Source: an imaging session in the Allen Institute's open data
# Most inhibitory cells in upper visual cortex rise with a three-millimetre twitch

A mouse resting in front of a film is not quite still. This one rocked its running wheel back by about three millimetres some six times a minute. Around each twitch, the inhibitory neurons of its primary visual cortex rose together, more than three times as strongly as when one film clip gave way to the next. A second later they parted company. The cells most excited by running lingered, while those that running barely moved or suppressed fell below their starting level.

Many of the running-related cells were also more active during once-only clips than during a much-repeated film, even when the mouse did not run. Through twitches and runs the population kept a precise record of that film. How much the inhibitory cells were active depended mostly on the animal's state, while the pattern across cells identified what was on the screen.

## The circuit and the experiment

Roughly one cortical neuron in five releases the inhibitory transmitter GABA. Other work has divided these neurons by their targets. Parvalbumin (PV) cells mostly inhibit the cell bodies of excitatory neurons, and somatostatin (SST) cells inhibit their dendrites. VIP cells mainly inhibit other inhibitory cells, especially SST cells, which inhibit them in return. In layer 1, just under the brain's surface, neurogliaform cells and their relatives control the dendritic tips where long-range inputs arrive.

In this five-month-old female mouse, a genetic label for GABA neurons placed the calcium indicator jGCaMP8s in these classes without distinguishing them. Every cell-type name attached to a result below is therefore a guess. A two-photon microscope followed eight planes, each 400 µm wide, from 40 to 320 µm deep, 9.5 times a second. That spans layer 1 to about the top of layer 4. The account rests on 518 cell bodies, leaving out likely duplicates and cells at the image edge. Activity is given as fluorescence above baseline (% ΔF/F), an indirect measure of firing, and changes are given in percentage points.

The session belongs to the passive stage of a learning study, with no task or reward. For 76 minutes the head-fixed mouse watched 55 clips once each, interrupted midway by 20 consecutive showings of one 81-second film. The logged film times appear to be two seconds early and were shifted accordingly. The mouse ran for 23% of the time. Neither the film images nor pupil and eye measurements were available, so arousal is an inference throughout.

## A twitch comes with a burst of inhibitory activity

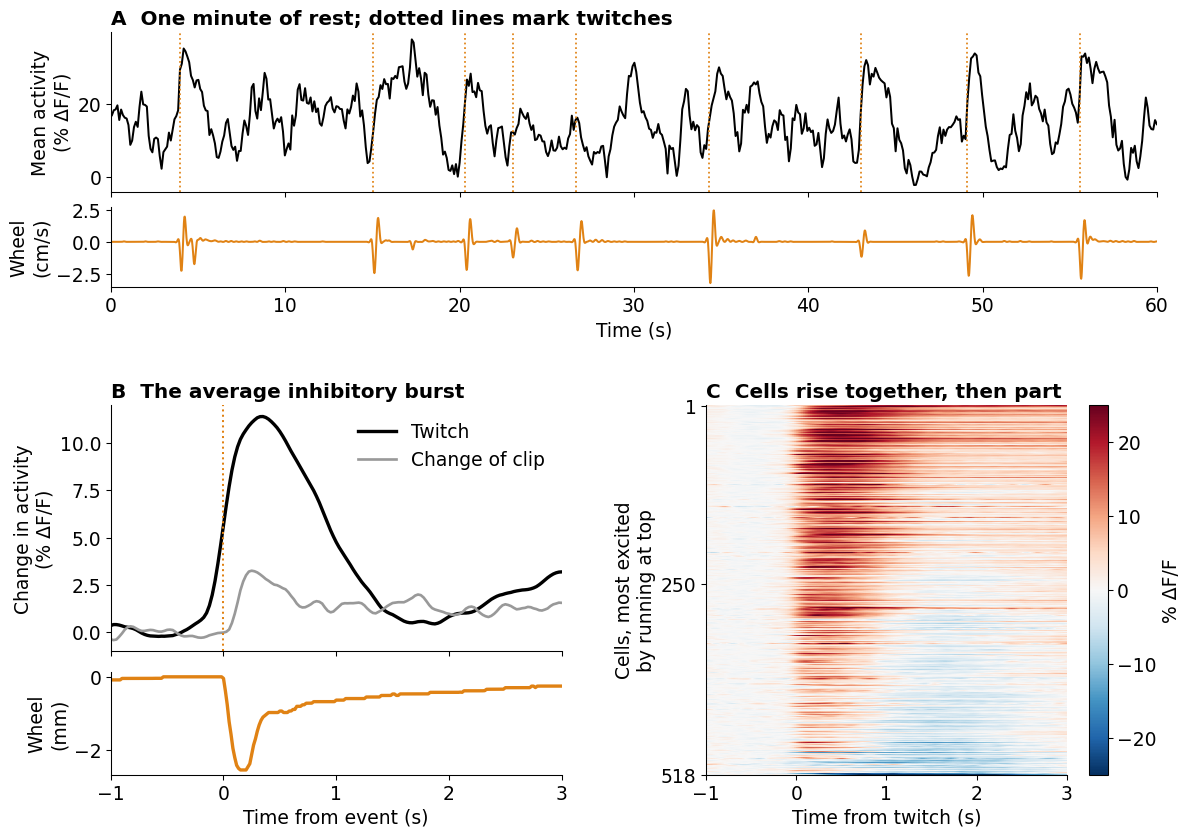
In 52 minutes of rest the mouse twitched 319 times, typically seven seconds apart. The movement was stereotyped. In 97% of cases the wheel first moved backwards, by a median of 2.6 mm in about 0.13 seconds, and then swung most of the way back (A, B).

Of the 518 cells, 430 (83%) rose more than they did at randomly shifted times, and only 21 fell. The population peaked 11 points above its preceding level after 0.35 seconds and stayed above half that height for 0.9 seconds. A change of clip raised it by only 3 points on average, although particular scenes could move it as much as a twitch did. Activity rose at 92% of individual twitches, against 50% of control moments. Twitches accompanied 49% of the 200 largest population bursts during rest, where chance would give 11%.

The cells began to rise about a tenth of a second before the wheel moved. Their burst also depended little on the size of the movement: it averaged 10 points for the smallest third of twitches (1.5 mm) and 11 for the largest third (4.3 mm). Both facts suggest an internal event that produces the movement and the burst together. The lead is only about one imaging frame, however, and the face or eyes could have moved first.

The film did not explain the burst. Twitches did not recur at particular scenes. For 107 twitches during the repeated film, the cells rose by 10 points, whereas the same scenes without a twitch gave no rise. Stray light from the surrounding mesh of labelled axons and dendrites was not enough either. That mesh also brightened, but 94% of the excited cells still rose when its entire signal was subtracted. Finally, a jolt in focus should brighten a cell in one plane and dim it in the next. Of 44 pairs lying at the same spot in adjacent planes, 39 brightened in both.

Similar events are known. Zimmer-Harwood and colleagues (2026) described brief back-and-forth wheel movements that coincide with whisking and precede pupil dilation. Ramadan and colleagues (2022) found that fidgets excited 26% of excitatory cells in visual cortex and suppressed 21%, though their events and criteria differed. The likely source here is a widely distributed input, such as a pulse of acetylcholine or noradrenaline, or excitation from motor-related areas. Inhibitory cells might also simply be following their excitatory neighbours, which were not imaged.

## After the burst, cells rank as they do in running

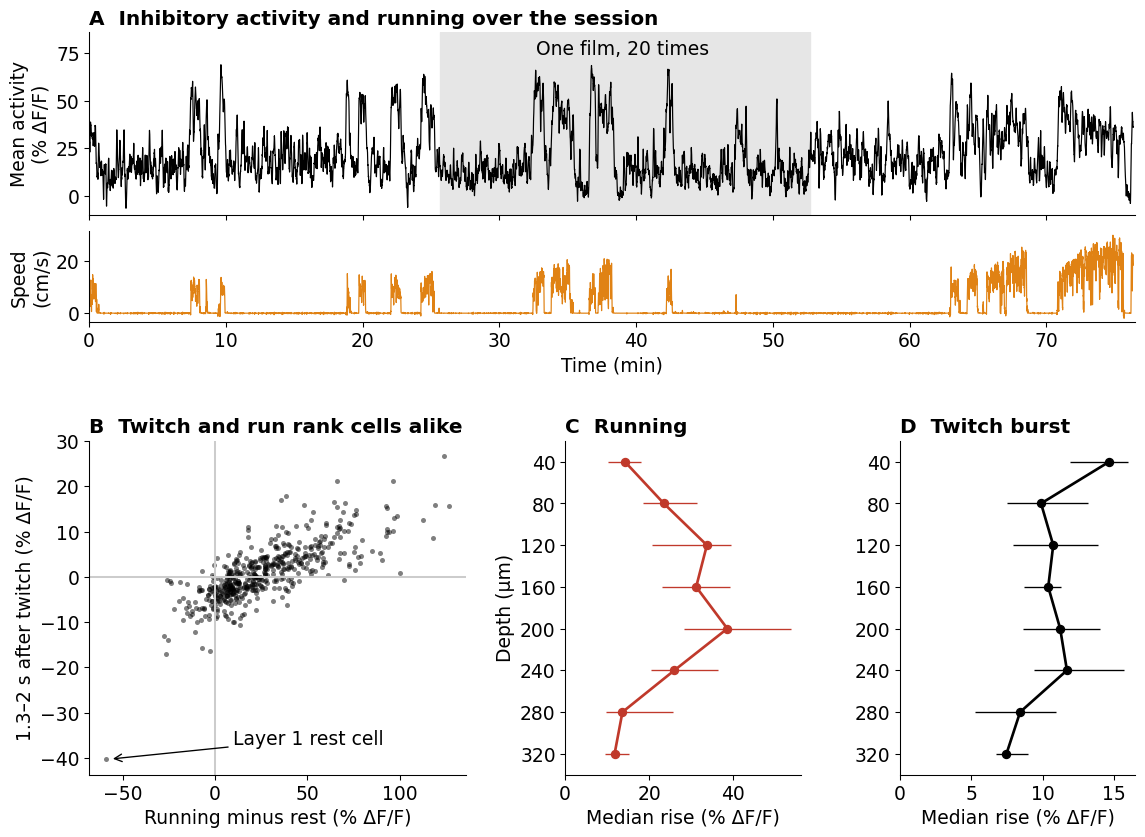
Between 1.3 and 2 seconds after a twitch, the population average was almost back to its starting level. That average concealed a split: 188 cells were still significantly above their starting level and 134 were below it.

A cell's place in this split closely matched its behaviour during real runs (B, where each dot is a cell). The rank correlation was 0.79, compared with 0.63 for the initial burst. It remained 0.73 after allowing for differences in the cells' signal size. Of the 33 cells suppressed by running, 26 were also suppressed in the wake of a twitch. The match was in order more than in sign, since nearly half of the lowered cells were ones that running excited.

Twitches also tended to come at a low point. Just beforehand, the fifth of cells most excited by running sat 5 points below their usual resting level. Measured against that usual level, only 53 cells were raised after the burst and 193 were lowered, in much the same order (0.71). Inferred firing dipped by about a quarter even in the cells most excited by running, so their lingering glow may be calcium still clearing.

The circuit thus passes from a shared burst into a brief lull, which leaves the rest-preferring cells lowest. Bugeon and colleagues (2022) found that an inhibitory cell's preference for arousal or rest follows its gene expression, including its excitatory and inhibitory acetylcholine receptors. Such receptors could give a brief pulse and a long run the same cell-by-cell signature. Alternatively, the cells that burst hardest may inhibit the others. This recording cannot separate the two mechanisms.

## Running acts most strongly in the middle of layer 2/3

Running raised mean activity from 15% to 41% ΔF/F (A). It excited 410 cells (79%) and suppressed 33 (6%). The rise was at least as large when the same film scenes were compared between running and rest. Broad excitation is the expected result, since PV, SST and VIP cells all increase their activity with locomotion during visual stimulation (Pakan and colleagues, 2016).

The effect depended strongly on depth (C; bars show 95% intervals across cells). The median cell gained 14 points at 40 µm, 34 points at 120–200 µm and 12 points at 320 µm. The same arch appeared among the brightest cells, which are least affected by background light. Suppressed cells were mostly deep, with 25 of the 33 lying at 200 µm or below, against half of all cells.

The twitch burst had no such arch (D). Between 77% and 89% of cells joined it in every plane. In layer 1 it was as large as the effect of running, 15 points against 14, whereas in the middle planes running was three times stronger. Layer 1 also seemed to have the largest burst, but that advantage disappeared among the brightest cells.

The arch probably reflects which cell types live at each depth. VIP cells, which respond strongly to locomotion, are concentrated in layer 2/3, and PV cells become more common below. The fast input at a twitch appears less selective about its targets.

## The running pattern lasts while the whole field dims

Inhibitory activity was a poor speedometer. In 10 of 11 long runs it declined between the early part of the run and the period 30–40 seconds in. On average it fell from 48% to 41% ΔF/F, while speed rose from 10 to 12 cm/s. During the longest run, nearly five minutes, the mouse doubled its speed from 10 to 20 cm/s and activity sank from 48% to about 30%.

The fade was not specific to the cells that running excited. Over those first 40 seconds, the most and least excited fifths both lost about 5% of their fluorescence, and the surrounding mesh lost 4%. The gap between the two groups barely changed through the longest run, from 75 to 71 points. After that run the population dropped to 1% ΔF/F, compared with 11% before it, and again all groups dimmed alike. Shorter runs left only a small, inconsistent undershoot.

Such even dimming could be shared adaptation, but it could equally be optical, since dilating blood vessels absorb light and alter two-photon signals (Yogesh and colleagues, 2025). The lasting contrast between cells suggests a sustained drive. Cholinergic axons in cortex stay active throughout walking, whereas noradrenergic axons decay (Reimer and colleagues, 2016).

The cells also seemed to anticipate runs, gaining 17 points in the two seconds before a start. However, all 14 starts that followed a long enough pause were preceded by small shuffles of the wheel. The early rise is therefore no evidence that these cells predict movement seconds ahead.

## Broadly active cells still identify each second of the film

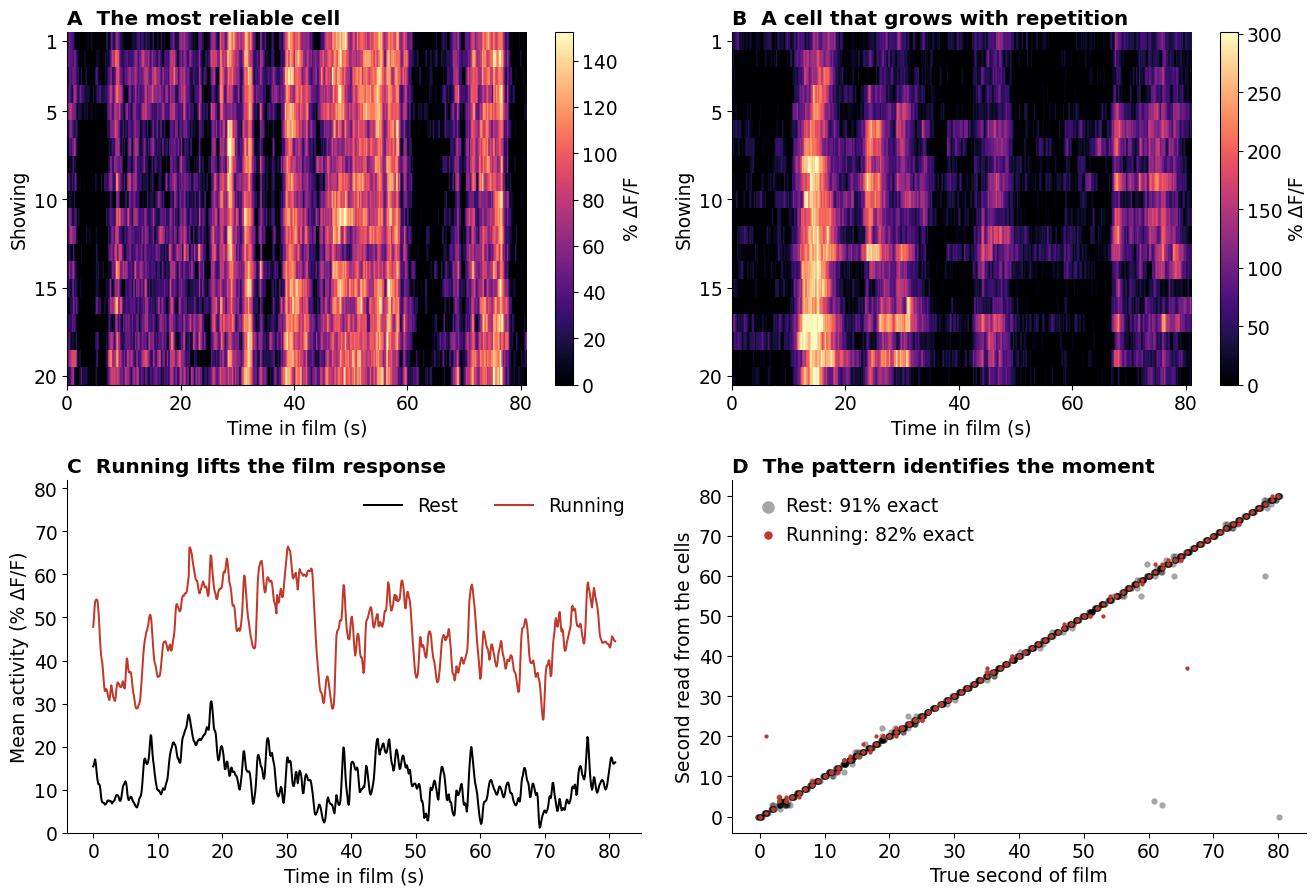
Nearly every cell carried visual information. Across the 11 showings spent entirely at rest, 515 of the 518 repeated their time course better than chance. The median correlation between two showings was 0.29, and it was still 0.26 after removing whatever each cell shared with its surrounding mesh. Cells suppressed by running were more reliable than the rest, at 0.38 against 0.28.

The activity was fairly dense. On a sparseness scale where 0 means equal activity in every second of the film and 1 means activity in only one second, the median cell's inferred firing scored 0.48. In the 220 cells with the cleanest signals, distinct calcium transients came five to seven times a minute at rest, rose about 49 points and lasted 1.5 seconds. These probably reflect swells of firing rather than single spikes. Only eight cells had the strongly skewed activity of a cell that is usually quiet and occasionally bursts.

The cells nevertheless preferred different moments. Two cells' average film responses typically correlated at just 0.13, whereas two independent averages from the same cell correlated at 0.70. A linear readout of the population named the exact second of a held-out showing 91% of the time, where chance is 1.2% (D). The population's mean activity alone managed 4%. The 56 cells of the shallowest plane managed 70% by themselves.

Running mainly lifted this pattern (C). In the median cell, the added activity was 2.7 times the standard deviation of its film response. Among reliable cells, the film-driven swings grew by a more modest 25%, ranging from almost nothing in the cells least excited by running to about 55% in the most excited. Single showings became no more faithful to the resting average. A readout trained only at rest still named the exact second 82% of the time during four minutes of running, and 86% of the time in seconds containing a twitch burst.

A plausible explanation is that each inhibitory cell pools a somewhat different set of visually tuned inputs, while the state signal is largely added on top. Many dense but different responses are then enough to mark each moment. This shows that the information is present, not that the brain reads it from these cells.

## The running cells are quieter during the repeated film

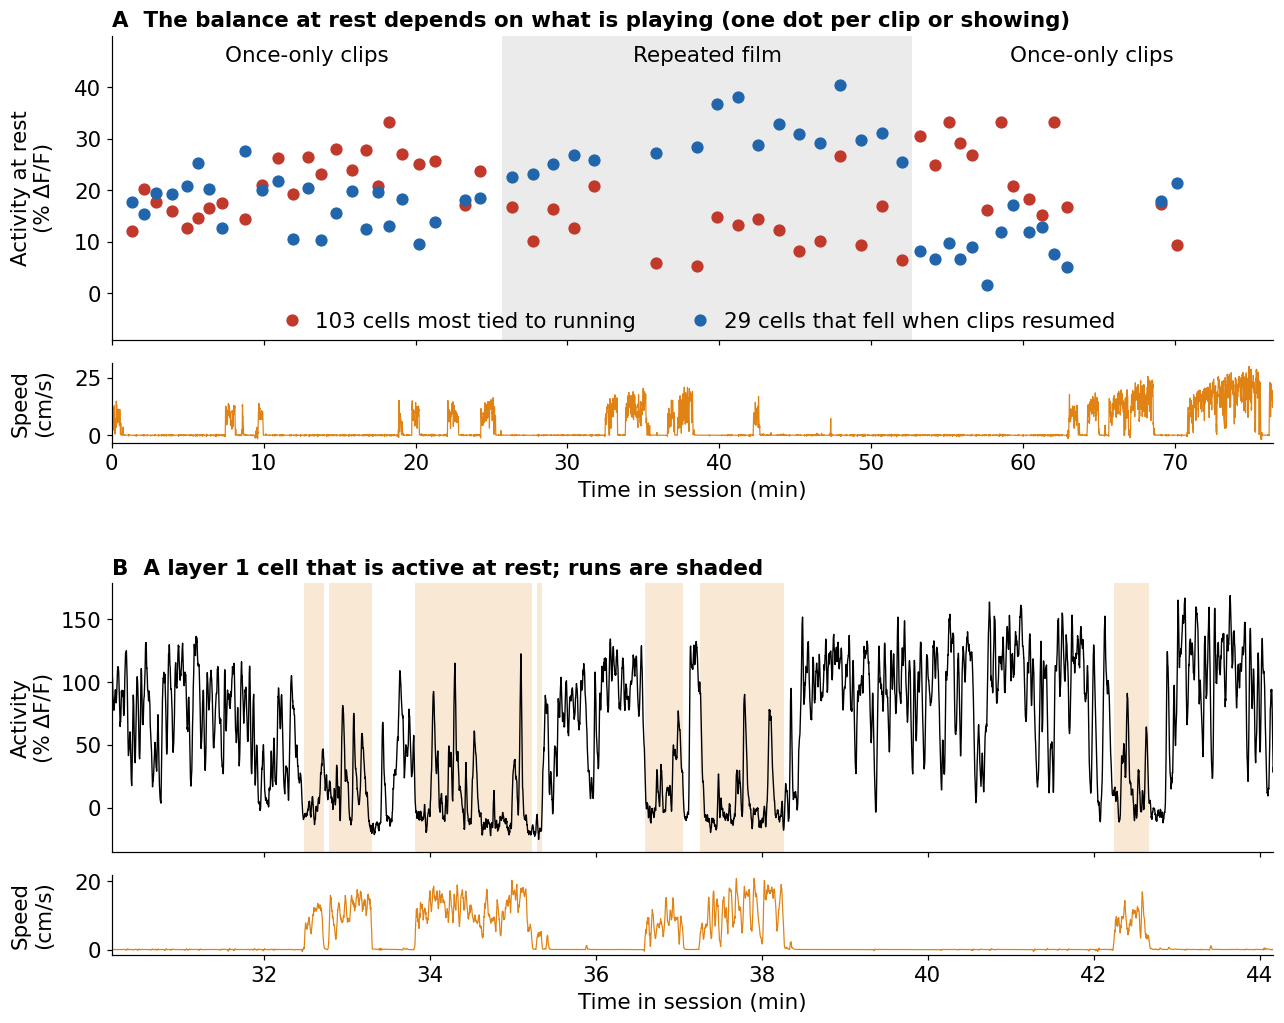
After 27 minutes of the repeated film, the once-only clips resumed while the mouse was at rest. Comparing the four minutes on either side, the fifth of cells most tied to running earlier in the session rose from 11% to 31% ΔF/F (A). The fifth least tied to running did not change on average. Twitches did not account for the shift, numbering 35 before and 30 after, and it came within seconds, too fast for the slow drift in focus.

This was largely a return to an earlier level. At rest, the running-related cells averaged 21% during the opening clips, 13% during the repeated film, and 22% from four to ten minutes after it. They exceeded their repeated-film level in 35 of the 38 clips with enough rest to compare.

Across the population, 194 cells rose by more than 10 points when the clips resumed and 29 fell by more than 10. The falling cells were barely affected by running and unusually faithful to the repeated film, with a median reliability of 0.47. They were picked for falling, but they had also risen when that film began, from 17% to 24%. Their further climb across showings was absent from fluorescence not adjusted for a moving baseline.

VIP cells are driven by novel images and suppressed by familiar ones in trained mice (Garrett and colleagues, 2020). A tempting guess is that fresh clips recruited VIP cells, which then suppressed a small group of SST cells. But the running-related cells were already down to 14% in the first four showings, so this one film may simply have differed in contrast or motion, or roused the mouse less. Their unadjusted fluorescence did fall over later showings, by 14% against 7% in the typical cell, which could be habituation or drift. Whether the mouse had seen any of the material before is unknown.

## Three unusual cells

One large layer 1 cell, about 19 µm across against a typical 14, behaved opposite to the population (B in the last figure). It was strongly active at rest and fell from 72% to 13% ΔF/F during running, more than twice the drop of any other cell. It fell in all 18 runs longer than 15 seconds, even as its surroundings brightened. After a twitch it dropped by about 45 points, with the trough at 1.5 seconds. Bugeon and colleagues found rest-preferring subtypes among both putative neurogliaform cells and layer 1 VIP cells, and this could be either. If it inhibits dendritic tips, its targets would be briefly released after each twitch.

The most reliable cell lay at 240 µm (A in the film figure). Its single showings correlated at 0.81, with sustained plateaus that switched on and off at the same scenes each time. Running lowered it by about 19 points, making it an extreme case of the tendency for suppressed cells to follow the screen closely.

A cell at 320 µm changed as the film repeated (B in the film figure). Its response to one scene grew from 95% ΔF/F on the first showing to about 160% on the third and about 240% on the last three, and its weaker responses to other scenes grew too. Its fluorescence between responses showed no matching rise, so drifting focus is an unlikely cause. It was also among the 29 cells that fell when the clips returned. It may have been gaining input or becoming more excitable, but it was an exception: the population showed no such growth.

## What this session adds

In one column of one mouse, twitches, runs and a change of viewing material engaged overlapping sets of inhibitory cells, over seconds to minutes, while the visual pattern remained readable through twitches and runs. Rest was itself broken about six times a minute by a burst that reached all the imaged layers. Whether those bursts reduce excitatory firing, or release it by inhibiting other inhibitory cells, depends on cell identities and targets that this recording does not reveal.

